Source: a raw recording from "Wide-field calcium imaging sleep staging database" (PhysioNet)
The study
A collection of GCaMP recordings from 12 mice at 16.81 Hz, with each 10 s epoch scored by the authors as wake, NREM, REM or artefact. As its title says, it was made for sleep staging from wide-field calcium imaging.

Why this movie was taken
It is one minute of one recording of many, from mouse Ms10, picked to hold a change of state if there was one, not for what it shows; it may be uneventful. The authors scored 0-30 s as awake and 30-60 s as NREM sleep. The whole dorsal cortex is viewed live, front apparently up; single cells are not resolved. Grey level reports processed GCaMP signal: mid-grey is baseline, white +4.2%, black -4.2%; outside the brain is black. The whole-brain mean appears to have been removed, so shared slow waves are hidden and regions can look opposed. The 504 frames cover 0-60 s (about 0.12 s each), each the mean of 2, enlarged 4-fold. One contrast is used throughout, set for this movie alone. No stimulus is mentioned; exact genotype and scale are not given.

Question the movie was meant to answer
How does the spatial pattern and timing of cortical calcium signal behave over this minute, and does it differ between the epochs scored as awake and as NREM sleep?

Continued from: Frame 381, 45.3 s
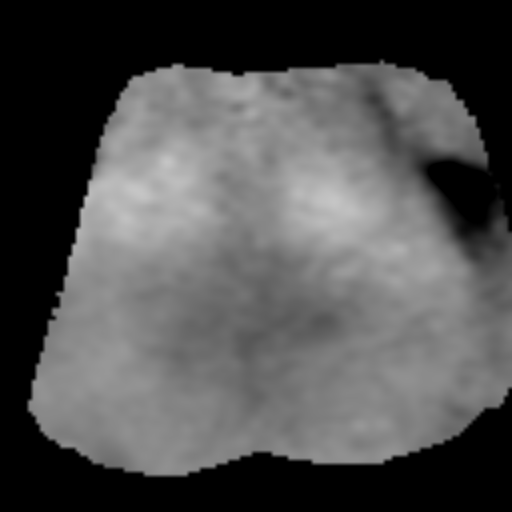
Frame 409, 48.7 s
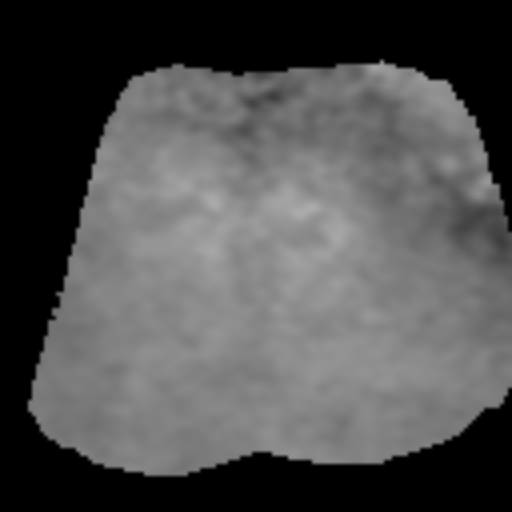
The sensorimotor burst ends quickly in both hemispheres, so within scored NREM the strong contrast between areas lasted only about a second. By 46.0 s the lateral part has faded on both sides and the midline parietal low has largely recovered, leaving smaller medial patches that dim over the next second. A brief twitch or micro-arousal could end this way as motor drive and limb feedback stop, but so could a slow wave leaving these areas; the decay does not separate them.

Retrosplenial cortex then rises from about -0.6% during the burst to +0.5% by 47 s, and visual cortex sits above the mean mainly on the edge-disturbed side, while lateral somatosensory cortex is low, more so opposite the disturbance. These differences soften by 48.7 s. The rebound may be posterior recovery after the burst, though sinus blood volume could add at the midline. The anterolateral dark area shrinks over about three seconds, outlasting the burst; its shrinkage would lower other cortex slightly through mean removal, so it cannot explain the posterior recovery. The fixed fine flecks return in medial sensorimotor cortex from 46-47 s, so its slight remaining lead is uncertain.

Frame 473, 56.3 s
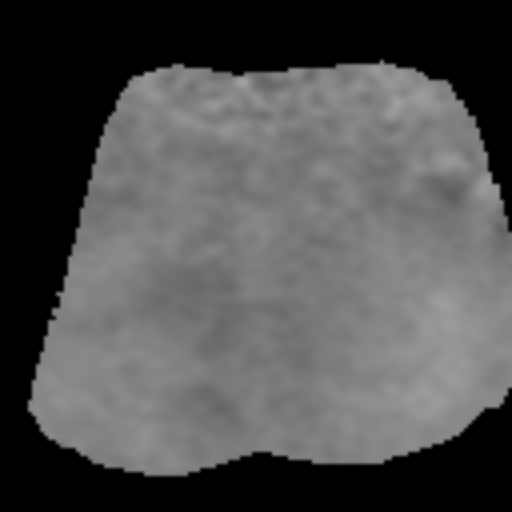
Sensorimotor cortex is recruited again in both hemispheres within scored NREM, this time without an off-scale edge disturbance and as two rises about two seconds apart. The first peaks near 50.2 s; lateral somatosensory cortex eases slightly by 50.8 s, then climbs to about 1.1% by 51.8 s with medial sensorimotor and frontal cortex following by 52.1 s. Across this second rise the peak moves from lateral somatosensory toward medial motor cortex over about 0.7 s on both sides, while retrosplenial and visual cortex lie 0.5-0.7% low. The smooth patches make displaced vessels an unlikely explanation. Repeated slow waves coordinated by callosal and thalamic input, their common part hidden, now seem as plausible as twitches, and the mirrored inward shift could be travel or lateral areas simply leading.

The sensorimotor contrast is halved by 52.7 s. Parietal cortex then rises briefly at 53.2 s as visual cortex opposite the edge-disturbed side falls to about -1%, and both are gone by 54.0 s. Medial parietal and limb cortex is slightly high at 55.0 s, with lateral somatosensory cortex low and that visual area now raised; by 56.3 s the weak lead lies in lateral posterior cortex, mainly on the edge-disturbed side, while medial parietal cortex dips opposite. Cell groups are probably still taking turns, but scored wake also showed such shifts.

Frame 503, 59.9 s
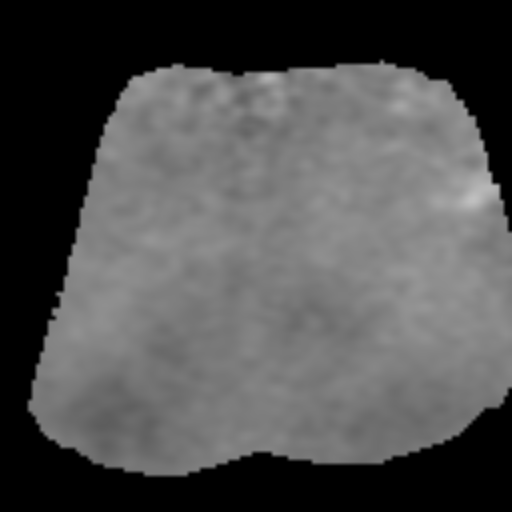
Activity in NREM-scored cortex passes from lateral posterior and visual toward parietal areas, most clearly on the edge-disturbed side. Lateral visual cortex leads weakly, by about 0.4-0.6%, at 56.9 s while motor cortex lies low, then its lead flattens. By 58.7-58.9 s a broad parietal band, reaching lateral parietal cortex, is high on both sides with paired motor lows. Visual cortex drops about 1% below the mean by 59.3 s, most on the edge-disturbed side, where it partly recovers by 59.9 s as the opposite visual low persists; by then parietal cortex has also fallen below the mean and lateral somatosensory cortex has risen. Thalamic and callosal input may recruit these areas in turn, leaving visual cells relatively quiet as a slow wave passes. The visual lead dims before the parietal lead builds, which fits successive local events better than one steady travelling front. The anterolateral edge brightens from 58.1 s, which through mean removal would slightly oppose the parietal rise, not create it.

Over the minute, paired, shifting contrasts occur in both scored states. The strongest contrast and optical disturbance occur in wake, but no pattern here identifies NREM, whose shared slow waves remain hidden.

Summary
Dorsal cortex behaves as linked areas whose activity, reported by GCaMP relative to the whole-cortex mean, shifts within about a second, usually in both hemispheres together, on top of a slower swing lasting tens of seconds. Callosal connections and shared thalamic or arousal input probably pair them. In scored wake, posterior cortex fell behind anterior and lateral areas by 7.6 s, then medial sensorimotor cortex led at 10.2-12.8 s. The strongest contrast came at 15.7-16.4 s: sensorimotor cortex rose as parietal cortex fell, probably with movement, since fine vessel-scale pattern jumped and both anterolateral edges changed. Sensorimotor cortex then sat below the mean, deepest near 21-22 s, and a retrosplenial-parietal dome peaked near 24.9 s. Parietal areas climbed further around the scored transition at 30 s, to about 2% near 31 s. In scored NREM, parietal and lateral somatosensory leads alternated, medial sensorimotor cortex surged at 44.7-45.3 s and twice more at 50.2 and 52 s, and activity passed from visual to parietal cortex at 56.9-58.9 s. By 59.9 s contrasts were weak.

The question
This movie answers it partly. It shows the pattern: mostly paired regional contrasts, some one-sided, changing over fractions of a second to several seconds. It does not show a wake-NREM difference that can be trusted. Contrast between areas averaged 0.56, 0.82 and 0.69% in the three wake epochs and 0.59, 0.47 and 0.42% in the NREM epochs, and changes around once per second were larger at 40-60 s than in the two calmer wake epochs. Other recordings of this mouse do not repeat this consistently: one also flattened into NREM, but had begun to do so while awake; another was no flatter in NREM; and one scored awake throughout stayed at 0.40-0.46%. The parietal lead begins before 30 s and crosses it. Mean removal hides shared slow waves, and one transition in one mouse cannot establish a state effect. In other work slow waves also occur in resting wakefulness (PMC5401891) and can be confined to single areas in sleep (PMC6342525).

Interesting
1. Medial sensorimotor cortex rises as parietal cortex falls in both states (16.0 and 45.3 s), and the same arrangement appears more calmly at 6-9 s. One circuit may serve waking movement and sleep twitches or micro-arousals, or the map may be a standing mode of cortex. The resemblance is moderate to good, but the wake peak scales with a fixed fine texture also seen in other recordings of this mouse, so it is partly optical; the smoother NREM burst is better evidence of activity. Test with video, EMG and EEG, unsubtracted data, and reflectance or calcium-insensitive fluorophore controls.

2. After the probable movement, sensorimotor cortex stays low before the posterior dome appears near 24.9 s. This could be post-movement quieting followed by a resting network, but the same fixed texture reverses sign over this stretch, so slow displacement or blood volume is at least as likely. Confidence is low from one sequence. Test by aligning many movements to haemodynamically corrected signal.

3. Paired areas sometimes separate: one lateral parietal region rises largely alone at 3.3-4.8 s, and one visual area falls alone at 41.4 and 53.2 s. Local inputs may override shared drive, including in NREM. Confidence is moderate for the asymmetry, low for its cause. Test with bilateral electrodes, and by silencing callosal axons to see whether pairing weakens.

